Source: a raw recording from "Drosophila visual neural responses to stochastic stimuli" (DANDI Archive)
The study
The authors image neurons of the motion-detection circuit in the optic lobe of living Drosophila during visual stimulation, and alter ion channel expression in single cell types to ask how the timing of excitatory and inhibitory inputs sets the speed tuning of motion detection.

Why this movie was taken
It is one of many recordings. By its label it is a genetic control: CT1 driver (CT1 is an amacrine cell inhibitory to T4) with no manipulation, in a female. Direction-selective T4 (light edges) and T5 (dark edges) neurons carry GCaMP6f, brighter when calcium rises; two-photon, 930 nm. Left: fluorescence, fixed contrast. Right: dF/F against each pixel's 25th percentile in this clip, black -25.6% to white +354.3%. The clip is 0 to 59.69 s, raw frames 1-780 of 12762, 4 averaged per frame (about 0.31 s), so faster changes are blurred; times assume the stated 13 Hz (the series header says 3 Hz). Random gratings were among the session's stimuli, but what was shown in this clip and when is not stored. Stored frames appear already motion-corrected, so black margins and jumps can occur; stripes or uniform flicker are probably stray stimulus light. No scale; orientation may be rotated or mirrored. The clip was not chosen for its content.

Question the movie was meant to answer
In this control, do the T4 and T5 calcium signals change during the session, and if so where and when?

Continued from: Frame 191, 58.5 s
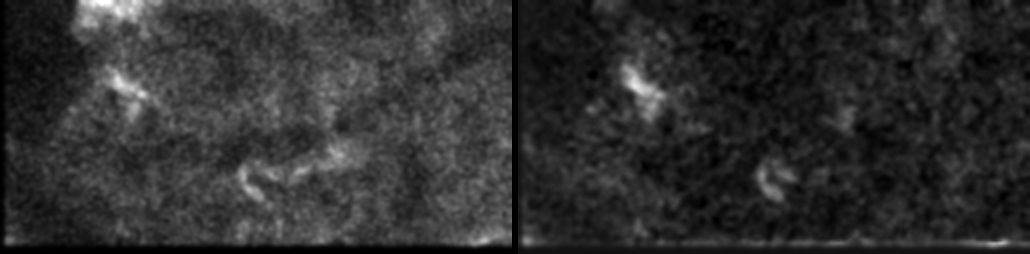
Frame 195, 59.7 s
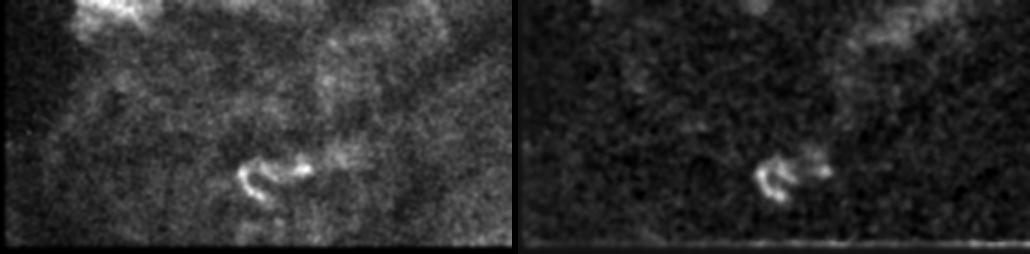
T4/T5 activity passes from one set of processes to others, as some cells clear their calcium and others gain it. The branched process below the edge patch declines steadily from 58.5 s and is close to baseline by 59.4 to 59.7 s, a pace compatible with calcium removal plus GCaMP6f decay. Meanwhile the hook strengthens to about 250% dF/F at 59.1 to 59.4 s without moving, and its beaded branch along the central oblique process joins it. Higher in the neuropil, a small spot is joined by 59.1 s by a curved band reaching toward the upper border; its inner end has faded by 59.7 s while the outer part stays raised.

The upper band shifts toward the upper border, but the sites do not form one front crossing the arbor as the waves at 11 and 33 s did. This fits motion along another axis of the retinotopic map, or cells with different preferences driven one after another. The hook stays active for over a second, as it did from 10 s, so its cells may receive longer drive. The edge patch holds its place, making refocusing an unlikely main cause. The clip ends mid-response, so the rest of the bout and its stimulus remain unknown.

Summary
T4 and T5 neurons compute local motion of light and dark edges in the fly's optic lobe and are known to send direction-sorted, retinotopic axons to the lobula plate. CT1 inhibition, intact here, reaches both T4 and T5 and helps shape their responses. GCaMP6f showed a mostly quiet arbor interrupted by separate bouts. Activity present at 0 s faded by 2.5 s. From 9.2 s a hooked neurite and a margin group responded in place, then from 11.1 to about 13.8 s a calcium wave crossed from an outer string of puncta to the far border. A weaker wave took the same direction from 23.4 to about 26 s. The strongest ran the opposite way, crossing from 32.9 to 35.7 s along an oblique strip to the same outer string, which decayed until about 38 s. A weaker wave repeated that direction from 45.2 to 47.7 s. A bout from 57.5 s lit separate sites without one travelling front. Brief sequential excitation of neighbouring cells by a moving feature probably explains the waves. Bouts occur at nearly the same times in three other control flies, so a shared stimulus probably drives them. All durations depend on the assumed 13 Hz.

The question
Partly answered. T4/T5 calcium clearly changes during the clip, both in place and in time. The frame at 0.0 s shows confined activity, 20.3 s near-silence, 33.8 and 35.1 s the same wave at successive sites, and 59.7 s a different pattern with the hook and an upper band active. Site and peak time are tightly ordered in all four waves, and landmarks stay put apart from a small sideways shift at 33.2 s, so refocusing is not the main cause. Waves in one direction start 12.3 s apart, as do those in the other. Stimulus identity, T4 versus T5, layer and preferred direction cannot be determined. The clip covers only about 6% of the recording, so it shows neither whole-session trends nor the effect of altering CT1.

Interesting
1. Waves crossed the same arbor in both directions, and some processes took part in both: the outer string was among the first to respond at 11 s and among the last at 35 s, and the hook was active at 10 to 13 s, at 34.5 s and at 59 s. Terminals with different preferred directions may be intermixed in this plane. Sure of the travel, unsure of the cause; test with single edges in known directions and layer markers.

2. The 33 s wave advanced at two levels that ended as one continuous front. One extended edge may have driven two parts of the map, or two layers. Moderately sure; test by mapping receptive fields with small stimuli and volumetric imaging.

3. In each direction the second wave, 12.3 s after the first, recruited only about a third to a fifth of the area. The second was also clearly weaker in two other control flies, though in a third the last wave was nearly as large as its partner. This suggests a stimulus difference, such as contrast polarity, that T4 and T5 cells sample unequally here, more than adaptation or behavioural state. Moderate confidence in the pattern, low in the cause; test with light and dark edges shown separately in T4-only and T5-only lines.

